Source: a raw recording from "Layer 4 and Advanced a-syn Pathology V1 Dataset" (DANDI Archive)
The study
Alpha-synuclein preformed fibrils, which seed Lewy-like aggregates, were injected into mouse primary visual cortex (V1). Neuronal calcium was then imaged there in vivo, in layer 4 at 3-6 months and in another mouse line at an advanced stage.

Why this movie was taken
It is one of many runs, not chosen for its content, and may be uneventful. It is a spontaneous activity run in live Scnn1a-Cre:GCaMP8s mouse 1085, 6 months after injection; the file does not say whether fibrils or control. Two-photon imaging of GCaMP8s, mainly in layer 4 excitatory neurons; it brightens when they fire and does not label aggregates. Left: fluorescence, fixed contrast. Right: same field, dF/F over each pixel's 30th percentile in this clip, 0% (black) to +128% (white); fine speckle is noise, embossed edges are tissue motion. Raw frames 1961-2560 of 3000 at 10 Hz, 4 averaged per frame (0.4 s), so faster events are blurred; 150 frames, 0-59.6 s. Rigidly aligned, smoothed, downsized; bleaching uncorrected. Scale not recorded; view may be rotated or mirrored.

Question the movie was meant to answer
What spontaneous activity do labelled V1 neurons show at this time after injection, and how is it distributed across cells and time?

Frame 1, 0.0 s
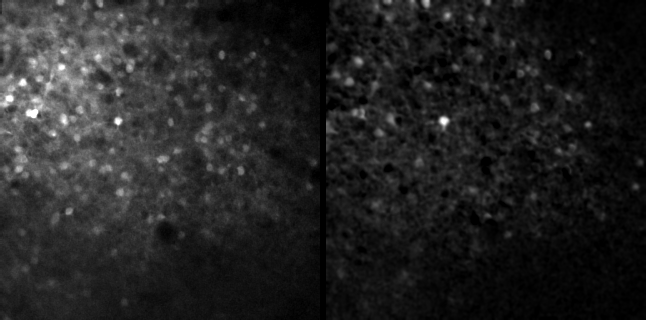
Layer 4 excitatory neurons of primary visual cortex are spontaneously active here, but strongly so in only a few cells at this moment. These neurons normally receive visual input from the thalamus, excite one another locally and pass activity mainly to layer 2/3, while inhibitory cells, largely unlabelled here, restrain them. When a neuron spikes, calcium enters through voltage-gated channels and GCaMP8s brightens, then decays over hundreds of milliseconds, so a 0.4 s frame merges nearby spikes into one signal.

One soma stands far above its own baseline, with a short stretch of process lit alongside it, which suggests a recent burst. Roughly a dozen or two others are modestly raised, and most labelled somata sit near baseline. Several cells bright in raw fluorescence barely register in dF/F, so their brightness reflects expression or steadily high calcium more than a fresh event. The surrounding neuropil is faintly elevated, from axons and dendrites, though noise and uncorrected bleaching could contribute. Large dark gaps in the raw image are probably vessels.

The run asks how such activity is spread across cells and time six months after injection. In other work, seeded alpha-synuclein aggregates disturb synapses and excitability, but this mouse's group is unknown and aggregates are invisible here.

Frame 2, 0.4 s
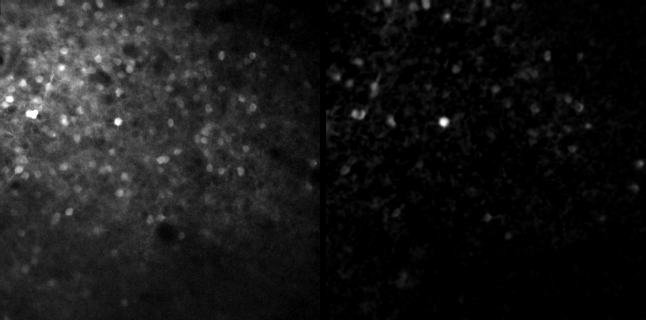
The shared signal falls by about a tenth across the whole field within 0.4 s, while a few somata keep their calcium. GCaMP8s clears quickly enough for this to be the end of a brief, weak wave of input in axons and dendrites. However, the dark gaps that are probably vessels dim by about the same fraction, and the tissue shifts slightly, so out-of-focus light or a change in overall brightness is probably part of the fall. It is too abrupt for bleaching, so bleaching was not the main cause of the earlier neuropil elevation.

The most active neuron stays near its previous level, so it has probably kept spiking rather than simply decaying from a single burst. The short stub beneath its soma has faded, which weakens my reading of it as an active process; slight motion may explain it. Several modestly raised neurons dim, whereas an adjacent pair and an elongated soma with a process hold or rise slightly. Strong somatic activity therefore remains sparse and does not simply follow the neuropil.

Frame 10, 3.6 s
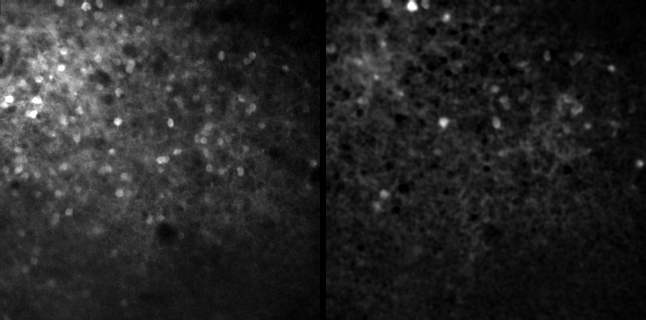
A shared signal returns after a quiet spell. The field sits near the floor of dF/F from about 1.2 to 2.8 s, begins to rise by 3.2 s and is clearly raised at 3.6 s, most strongly where labelling is densest. Bleaching cannot produce such a rise. Synchronous thalamic or recurrent cortical input, perhaps tied to arousal or movement, is a plausible source. The vessel-like gaps dim and brighten by similar fractions, though, so the lull is not purely silence in axons and dendrites.

About a tenth of the somata that are active at some point step up together at 3.6 s, but much of that step is shared with their surroundings. One soma near the field's edge brightens from 2.8 s, probably through repeated spiking, and two neighbours join late. The persistently active neuron fades through the lull, then recovers, so its firing probably slackened and resumed. The adjacent pair loses its early signal.

Many cell bodies now appear as dark holes in the neuropil. These are mostly labelled somata sitting at their own baseline while the surroundings rise, so they fit silent neurons. A small tissue shift at this step leaves the size of the rise uncertain.

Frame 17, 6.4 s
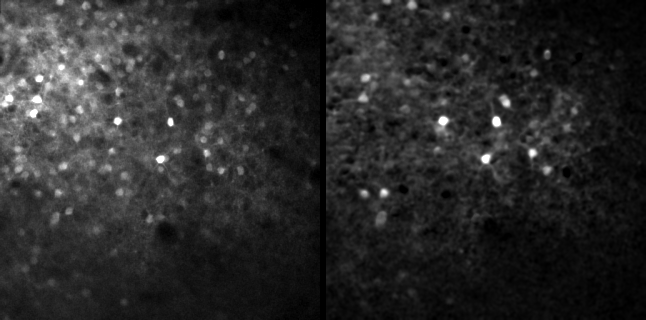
A small group of layer 4 neurons starts firing strongly, on staggered schedules rather than as one synchronous volley. The central neuron already active at 3.6 s climbs further by 4.4 s and stays high, probably through sustained spiking. Between 4.8 and 5.6 s two nearby neurons jump from weak or modest signals to among the strongest in the field, and an elongated neighbour follows more gradually. Two farther cells join at 5.6-6.4 s, while the early-active neurons at the field's edges fade.

Fine processes now light up with the two newly bright somata, consistent with spikes propagating back into dendrites and admitting calcium there. Some were faintly visible around one soma at 4.8 s, so local input or slight motion could contribute.

The shared signal dips at 4.0 and 5.2 s but reaches a new high at 5.6-6.4 s. Many more somata are modestly raised than at 3.6 s, nearly 40 against 16 above 40%, so shared input may favour this recruitment, though some of that rise is background common to cells and surroundings. Most labelled somata still stay low. Local excitation could link the neighbours; common input is equally possible.

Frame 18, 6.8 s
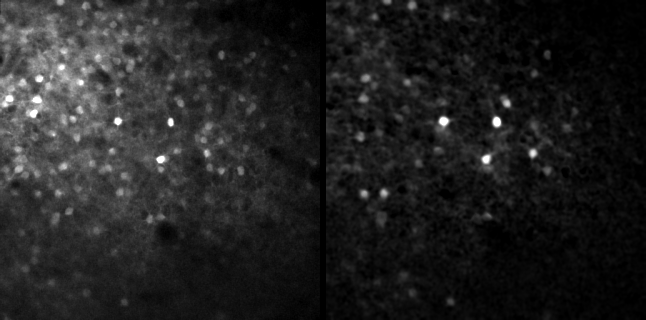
The strongly active layer 4 neurons keep their calcium while the shared signal drops by under a tenth within 0.4 s, as it did at the start. The three brightest somata and a fourth nearby cell remain high, so they have probably kept spiking, although the brightest are at the display's ceiling and small declines would be hidden. One of the two recently joined cells persists and the other loses about a quarter, while several weaker neurons dim. This again separates sustained firing in a few cells from the field-wide signal.

A brief wave of network input may be ending, but the vessel-like gaps dim as much as the tissue, so part of the fall is common to everything in view. The tissue is otherwise steady at this step. The fine branches below one bright soma vanish, which fits fast calcium clearance from thin dendrites, while a faint rounded patch beside them brightens and is probably another cell. Several dark soma-sized holes fill in because the neuropil around these quiet somata has dimmed, not because they have started to fire.

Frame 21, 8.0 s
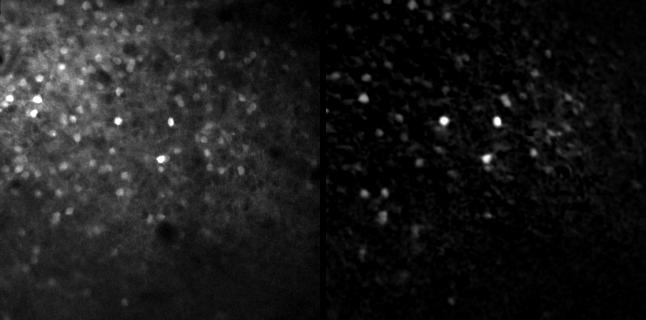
A core of three layer 4 neurons holds its calcium as the field slips into another shallow lull. The shared signal falls by under a tenth from 7.6 to 8.0 s, enough to bring much of the densely labelled region to its dF/F baseline. Most vessel-like gaps dim by a similar amount, so this is only weak evidence of silent axons and dendrites. The three strongest somata remain at or near the display's ceiling for the whole 1.2 s. Other cells in this field lose more than half their signal in 0.4 s, so the three are probably still spiking.

Their companions all decline. The fourth nearby cell falls by about half, while the elongated neighbour and the two later-joining cells each lose about a third. Elsewhere, one soma peaks at 7.2 s and is nearly gone by 8.0 s, as after a short burst, while two others strengthen at 7.6 s and persist.

The rounded patch below one bright soma is a separate neighbouring cell, which brightens at 7.2 s and then fades. Streaky, embossed texture points to tissue motion, so the weakest new signals remain uncertain.

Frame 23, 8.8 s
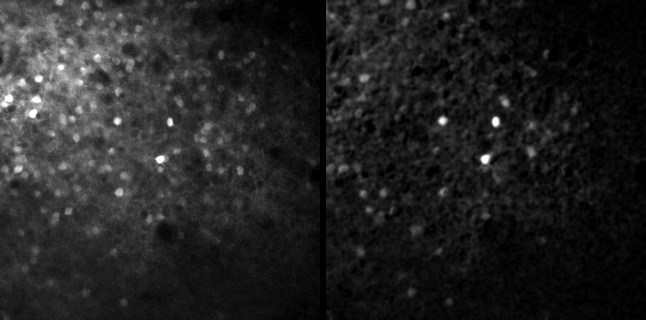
The shared signal returns after only a very brief lull. It rises faintly at 8.4 s, first in the densely labelled region, and spreads more widely by 8.8 s. The three core neurons stay near the display's ceiling throughout, so they have probably kept spiking whether this signal is low or raised.

Around them, participation turns over. One soma brightens at 8.8 s in both raw fluorescence and dF/F, consistent with a fresh burst. Another, bright at 8.0 s, fades over two frames, and the two later-joining cells slowly decline.

Branches reappear around one core soma at 8.4 s and are only partly traceable by 8.8 s. Calcium from back-propagating spikes is possible, but the tissue shifts sideways at both steps, and the fine structure changes with it, so motion may help reveal them. The dark soma-sized holes are mostly quiet labelled cells at baseline within brighter neuropil. The raw fluorescence changes by only about a tenth across this lull and its recovery, so the network probably never fell silent.

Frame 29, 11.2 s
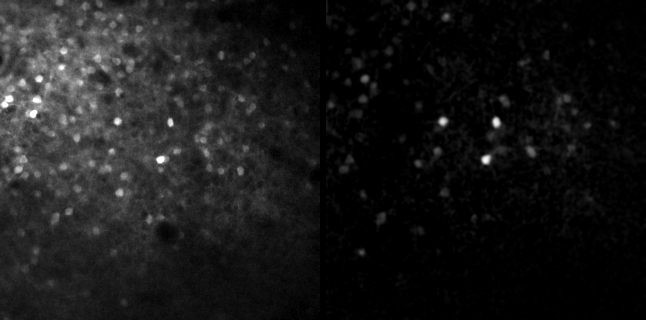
One of the three core layer 4 neurons briefly breaks away from the other two, so they do not fire as a locked unit. Its calcium drops from about 105% at 9.2 s to 65-80% at 9.6-10.0 s, then climbs back by 10.8 s, probably as firing slackened and resumed. The other two stay bright throughout. The fall shows that this cell can lose about a quarter of its signal in 0.4 s, which supports continued spiking in its partners, though tissue motion at 9.2-9.6 s may exaggerate the dip.

That dip comes just as axonal and dendritic signal peaks beside the core group, with fine processes traceable at 9.6 s, so shared input does not lift every cell. Meanwhile the soma that brightened at 8.8 s peaks around 9.6-10.0 s, joined by a few weaker neighbours, then fades.

By 11.2 s the shared signal drops within 0.4 s, enough to bring the dense region back to its dF/F baseline. The fall is only about 7% in raw fluorescence, and the vessel-like gaps share it, so it need not mean that axons and dendrites have fallen silent.

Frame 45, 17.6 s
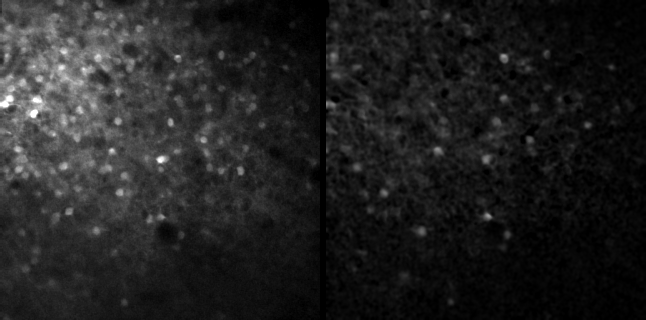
The core group of layer 4 neurons winds down, ending the episode of strong firing that built up from about 4 s. One member leaves first, already well below its partners at 11.6-12.4 s. The other two stay bright through 13.2 s, then decline gradually, with small rebounds, to modest levels by 17.6 s. This decline lasts seconds, longer than GCaMP8s clearance, so their firing probably tapered rather than stopped at once. Spike-frequency adaptation, inhibition or loss of input could all do this.

Activity passes to other cells: a distant soma builds from 12.0 s, peaks around 13.2-14.4 s and then fades. By 17.6 s two more have brightened in both raw fluorescence and dF/F, one beside a probable vessel. Both stand far above their surroundings while the tissue is steady, so fresh spiking is likely.

The shared signal rises at 12.0-12.4 s, vanishes from the dense region by 13.2 s, stays mostly low, then spreads widely by 17.2-17.6 s without reviving the core. Vessel-like gaps brighten too, so this last rise is only partly axonal and dendritic activity.

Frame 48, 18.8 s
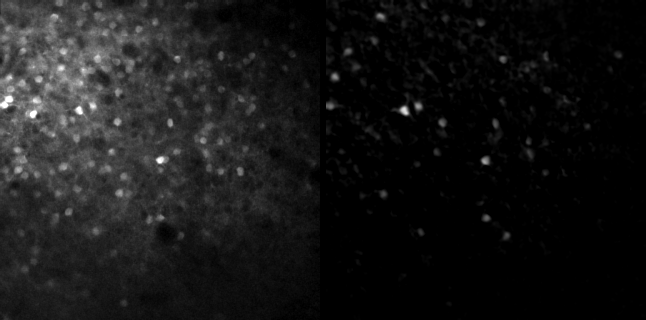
A neighbouring pair of layer 4 neurons starts firing just as the shared signal ends. One is only weakly raised at 17.6 s, emerges at 18.0 s and climbs to become the brightest soma by 18.8 s, in both raw fluorescence and dF/F, consistent with a build-up of spikes. The adjacent cell follows from 18.4 s. Local excitation or common input could explain the lag, as could different spike counts.

Short processes stand out from the brighter cell while the neuropil goes dark. That fits calcium entering its own dendrites with back-propagating spikes, though the tissue shifts at this step and scattered streaks appear elsewhere, so motion could contribute.

Other cells keep their own schedules. A soma near the field's edge builds up over 0.8 s, peaks at 18.0-18.4 s and halves by 18.8 s, as after a short burst, and a former core neuron rises briefly at 18.4 s before dimming again. The shared signal stays raised through 18.4 s, then falls by about an eighth. Vessel-like gaps dim as well, so the sudden darkness overstates how far axonal and dendritic activity has fallen.

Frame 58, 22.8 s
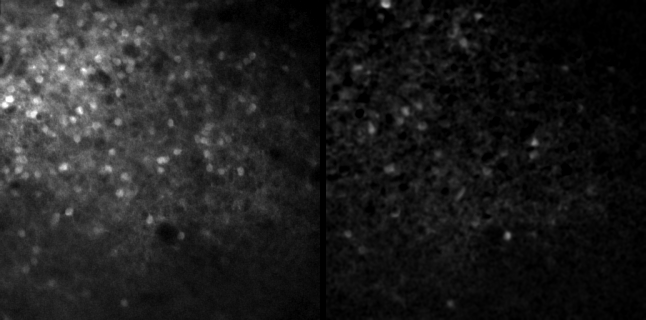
The layer 4 network spends most of this interval with only a few neurons firing weakly, and the whole field reaches its dimmest point so far at 19.6-20.0 s. That dimming is nearly uniform, about a quarter below 18.4 s. It includes vessel-like gaps and silent somata, so it is not simply silence in axons and dendrites. The neighbouring pair loses most of its calcium by 19.6 s, as after a short burst, but both cells remain above baseline to 22.0 s and become nearly equal, probably through occasional spiking. The former core soma still visible near the centre fades steadily and is almost gone by 21.2 s.

Activity shifts to other cells. Two peripheral somata peak around 20.8-21.2 s and fade, while the one beside the probable vessel strengthens by 21.6 s and persists. A soma at the field's edge is visible by 21.2 s and is the brightest by 22.8 s.

The shared signal rises faintly at 21.2 s, then broadly between 22.0 and 22.8 s, without a matching surge in most somata. Shared subthreshold input could contribute, but the gaps brighten by a similar fraction, so a general brightening is part of it.

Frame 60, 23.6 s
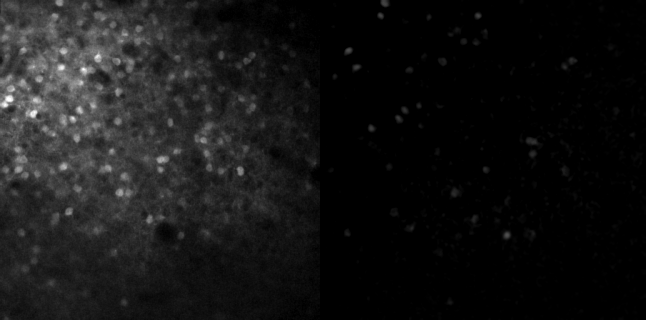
The shared signal fades again over 0.8 s, thinning by 23.2 s and reaching its dF/F floor by 23.6 s. Somata outlast it: the soma at the field's edge and the one beside the probable vessel both dim but stay above baseline. In the densely labelled region, one cell of a small cluster brightens at 23.2 s, consistent with a few extra spikes, while a nearby cell fades. The rest of the cluster holds, then all weaken together by 23.6 s. Falling input with few new spikes would produce this.

The dark gaps that are probably vessels dim too, by about a tenth against about an eighth in the tissue, so part of the fall is common to everything in view. A small shift around 23.2 s probably explains why a crescent-shaped signal becomes a whole soma and a thin streak gives way to a rounded cell body. The dark soma-sized holes disappear simply because the surrounding neuropil has dimmed. The many small, faint somata left at 23.6 s, including one that newly stands out near the field's edge, are therefore weak evidence of widespread firing.

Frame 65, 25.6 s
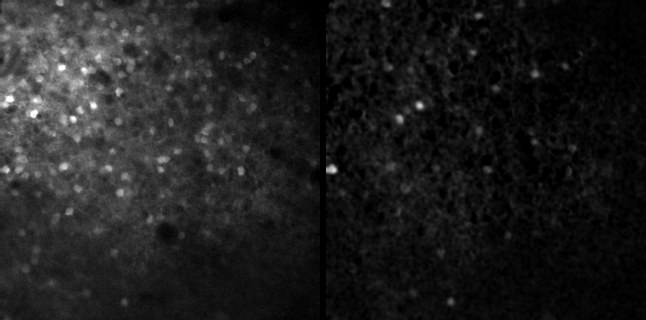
A few layer 4 neurons start firing strongly as the field comes out of its dim state. The faint somata dim together at 24.0 s, leaving the field almost dark. The shared signal then rises, proportionally most in the sparsely labelled region at 24.4 s, and spreads through the dense region by 25.2-25.6 s. It brightens vessel-like gaps as much as tissue, so axons and dendrites are not its only source.

One soma at the dense region's outer edge jumps at 24.8 s and stays high. Two members of the small cluster follow by 25.2 s, while the cell between them stays weak. They climb far more than their surroundings, so fresh spiking is likely, and common input to selected cells fits better than excitation spreading to every neighbour. The soma beside the probable vessel fades instead.

The tissue shifts slightly at 24.4 and 25.6 s, so the mouse may have moved. In other work, running raised visually driven activity in V1, but most excitatory cells, including those in layer 4, did not respond to running in darkness (PMC5030095). Whether movement drives these neurons is therefore unclear.

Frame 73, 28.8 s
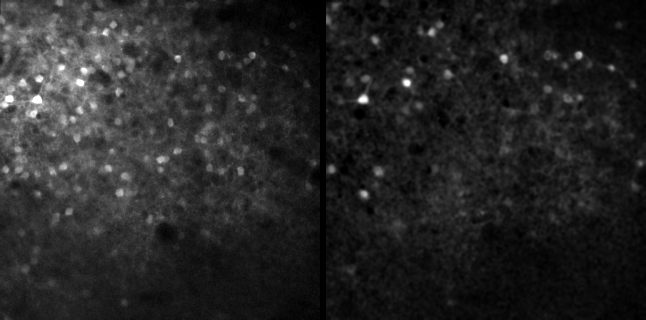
Strong firing passes from the small cluster to two other layer 4 neurons in the densely labelled region. The cluster's middle cell brightens at 26.0 s, just after its neighbours, then all three fade; this delayed entry weakens my case at 25.6 s for selective common input over local spread. By 26.8 s two new somata have brightened. One climbs close to the display's ceiling by 28.0-28.4 s and stays there, probably through sustained spiking, while the other peaks around 26.4-27.2 s and fades.

As that second cell declines, a triangular neighbour emerges from 26.8 s and nears the ceiling by 28.8 s. Its tapered processes remain lit when the shared signal is lower at 28.4 s, so calcium entering its dendrites with back-propagating spikes is convincing here. One process passes close to the fading soma, but that does not show a synapse.

The shared signal falls and returns twice. At 28.8 s about a dozen scattered somata step up within 0.4 s while the tissue is steady, the clearest common step since 3.6 s. Common input could drive it, but most of each step is shared with the surroundings, and vessel-like gaps brighten too.

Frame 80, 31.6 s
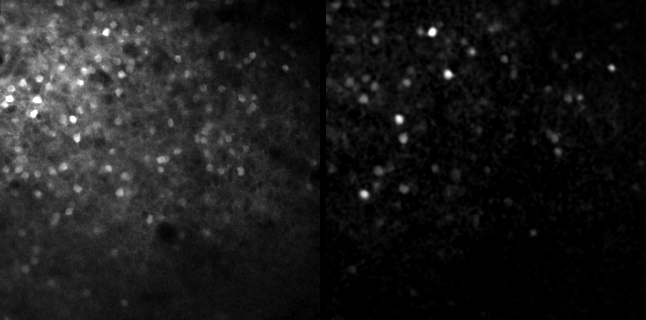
Strong firing passes to a third set of layer 4 neurons, which joins in sequence while the earlier pair winds down. The triangular cell and its partner hold to 29.6-30.0 s, fall to intermediate levels by 30.4 s and to about half by 31.6 s. One soma far from them climbs by 29.6 s; two more follow between 29.6 and 30.8 s. All three stay high to 31.6 s, probably through repeated spiking. They are separated by many quiet cells, so spread between immediate neighbours is an unlikely explanation. Another soma, low in the densely labelled region and active since 28.8 s, also climbs to about 100% by 31.6 s.

One of the three shows a tapered process at 30.4-31.2 s, consistent with dendritic calcium from back-propagating spikes. It vanishes by 31.6 s while the soma stays bright and the tissue is steady, so faster calcium clearance from a thin dendrite is a reasonable explanation.

The shared signal thins from 30.8 s. By 31.6 s it is almost gone where labelling is sparse but persists weakly in the dense region. Vessel-like gaps dim with it, so this partial lull is only in part a fall in axonal and dendritic activity.

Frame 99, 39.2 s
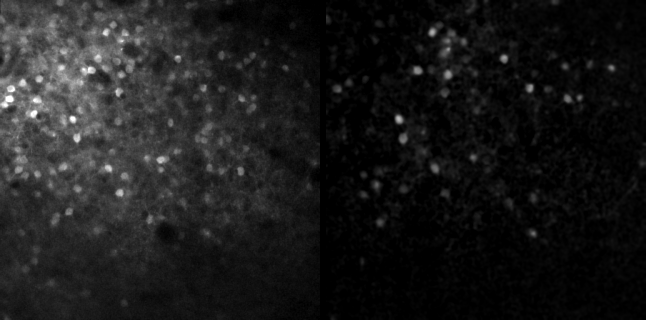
The strongest layer 4 neurons fade one by one while a roughly constant number of others stay moderately active, so firing becomes more even rather than more widespread. Of the four brightest somata at 31.6 s, one is already reduced by 32.8 s and nearly at baseline by 34.0-35.2 s. Another falls to a modest level by 34.0 s. A third stays strong to about 35 s, and the fourth holds the display's ceiling to about 36 s. Both then settle at intermediate levels. Their slow decline outlasts GCaMP8s clearance, so spiking probably tapered, perhaps through adaptation or inhibition.

A further neuron, modest at 34.0 s, jumps close to the ceiling at 34.4-34.8 s and stays strong to about 36 s. The first to leave returns near the ceiling at 38.0 s, also brightening in raw fluorescence, so it was probably recruited afresh. By 39.2 s it dims as its immediate neighbour rises, and several scattered somata also brighten. Local excitation or separate inputs could produce this handover.

The shared signal is broad at 32.8 s but low at 36.8 s, just before that return, so no strong field-wide wave accompanies it. Slight tissue motion at 35.2 and 38.0 s makes the weakest newcomers uncertain.

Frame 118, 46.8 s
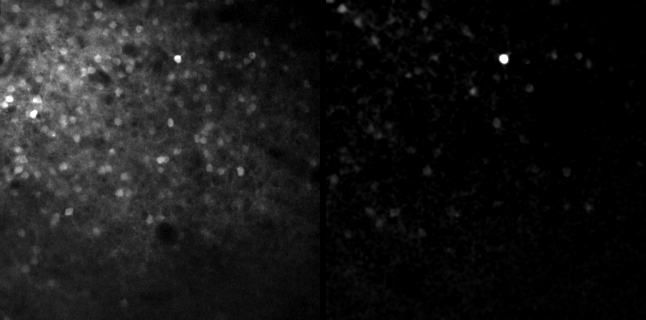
Layer 4 activity narrows from many moderately active neurons to one that dominates the field. At 39.2 s this cell is one of several bright somata. It climbs to nearly 100% by 40.0 s, wavers, passes the display's ceiling at 42.4-42.8 s and is still there at 46.8 s, bright in raw fluorescence too. GCaMP8s would have decayed over those seconds, so the cell is probably spiking repeatedly, and a strong, selective input or its own excitability could sustain it. Without the mouse's group or an aggregate label, this one cell is not evidence of pathological hyperactivity.

Another cell matches it briefly, jumping to about 100% at 39.6 s and fading over the next 2 s. Most others wind down by 41.6 s, including the pair involved in the handover. Two somata at the densely labelled edge brighten at 43.2 s and fade by 44.0-44.4 s, as after short bursts.

The shared signal is nearly absent at 41.6 s, rises weakly at 43.2 and 44.4 s with a gap between, falls again by 45.6 s, then weakly returns. At that later fall the dominant cell dims by about 15%, much as the field and the vessel-like gaps do, so a common dimming can explain its dip and it shows no clear pause in firing.

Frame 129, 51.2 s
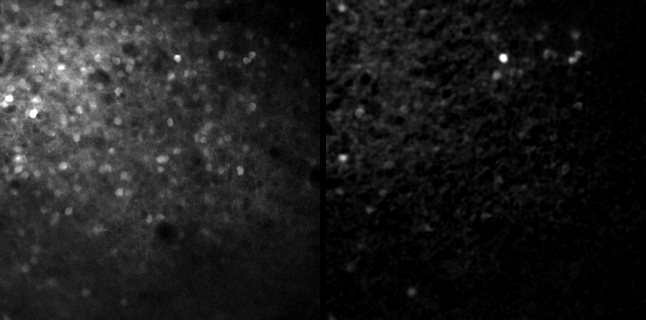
One layer 4 neuron keeps firing hard while a small group in the sparsely labelled region beyond it slowly becomes active. The dominant cell stays at or near the display's ceiling throughout, now nearly 9 s in all. That implies continued spiking, although its raw fluorescence peaks at 50.0 s and is clearly weaker by 51.2 s, so the rate may be easing. An adjacent pair in the small group strengthens by 48.4 s and persists, and nearby somata stand out more by 51.2 s. Shared input to this patch or local excitation could recruit them.

Elsewhere firing is brief or moderate. One soma near the dense edge flares at 50.0 s and loses over half its signal in 0.4 s. Another densely labelled soma rises by 48.4 s, fades by 50.4 s and returns at 51.2 s, when one at the field's edge brightens quickly, as with a fresh burst.

The shared signal nearly vanishes between 48.4 and 48.8 s, sparing these somata, then spreads widely by 51.2 s. Most vessel-like gaps dim and brighten with it, so both swings are partly common to everything in view. The tissue moves at 48.4 and 50.0 s but is steady for the final rise.

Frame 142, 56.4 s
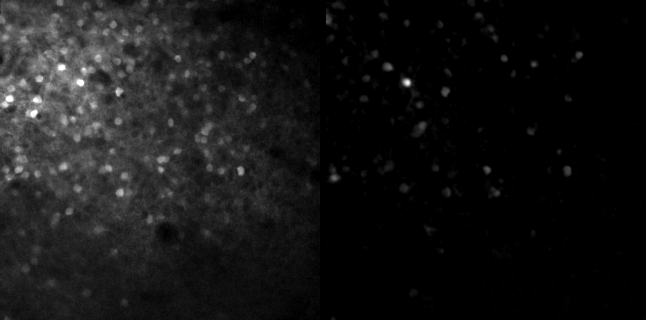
The dominant layer 4 neuron finally winds down, and activity spreads thinly over many cells before a different neuron fires hard. The dominant cell falls below the display's ceiling by 52.0 s, lingers near 100% to 53.2 s and falls to a modest level by 56.4 s. This supports the easing suspected from its raw fluorescence; adaptation, inhibition or loss of input could end such a run. The small group beyond it weakens too, leaving mainly one member of the adjacent pair.

In the densely labelled region, one soma jumps at 52.8 s and fades over seconds, while two nearby cells emerge by 54.4-54.8 s and strengthen by 55.2-55.6 s. Another neighbour leaps from near baseline at 55.6 s to about 70% at 56.0 s and becomes the brightest cell at 56.4 s, also brightening in raw fluorescence, consistent with a fresh burst.

The shared signal fluctuates weakly, then falls by about 7% as this cell reaches its peak, so no field-wide surge accompanies it. The tissue is steady at that step and the vessel-like gaps dim too. The scattered modest somata probably stand out because their surroundings have dimmed, and they need not be newly active.

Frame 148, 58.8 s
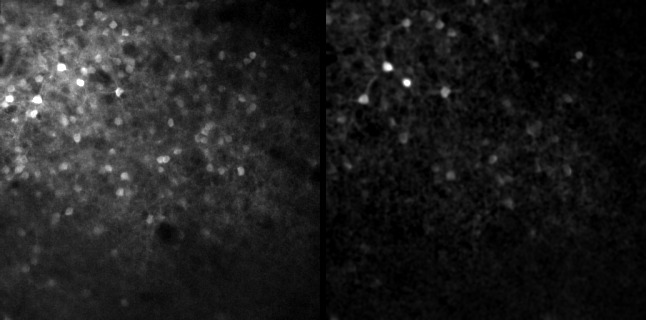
The layer 4 neuron that fired at 56.4 s turns out to be starting a sustained run rather than a single burst, and its neighbours join late. Its soma stays at or near the display's ceiling for most of the next 2.4 s, too long for GCaMP8s decay alone, so spiking probably continues. The adjacent cell climbs steadily from about 40% at 56.4 s to 80% at 58.0 s, then nears the ceiling by 58.8 s. Two others brighten sharply in that last 0.4 s: one had been faint since about 57.2 s, while the other had faded from its earlier modest signal.

Both late joiners show processes, consistent with dendritic calcium from back-propagating spikes. One process curves toward the adjacent active cell, but this does not establish a connection.

The shared signal stays low through 58.0 s, then spreads from 58.4 s, so common input could recruit the late pair. The vessel-like gaps brighten as well, so the rise is partly common to everything in view. The tissue is steady, though, which makes motion an unlikely reason for the processes to appear.

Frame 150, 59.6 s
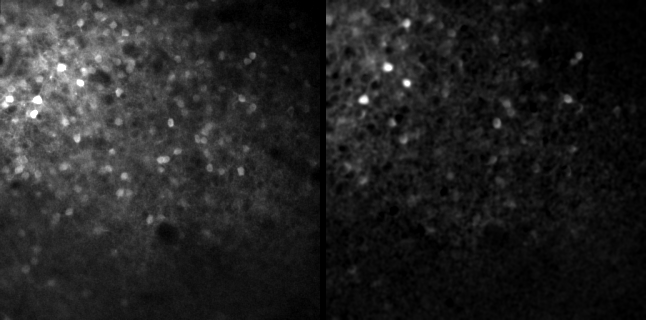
The two late joiners part ways, so whatever recruited them at 58.8 s did not drive them equally. One climbs to the display's ceiling by 59.2 s and holds there with the two earlier-active layer 4 neurons, making a trio that is probably still spiking. The other loses about half its excess signal by 59.2 s and is close to its surroundings at 59.6 s, as after a short burst. A fourth cell near the dense region's edge climbs steadily, from 60% at 58.8 s to nearly 100% at 59.6 s.

The persistent joiner's curved process brightens with its soma, strengthening the case for dendritic calcium from back-propagating spikes. It then fades while the soma stays bright and the tissue is steady, most simply through faster dendritic clearance.

In the sparsely labelled region, one soma brightens at 59.2 s and another at 59.6 s, so recruitment remains staggered. The shared signal rises further in the dense region, where quiet somata stand out as dark holes at their own baseline. The clip thus ends as it ran: strong firing in a few changing neurons, with most cells near baseline.

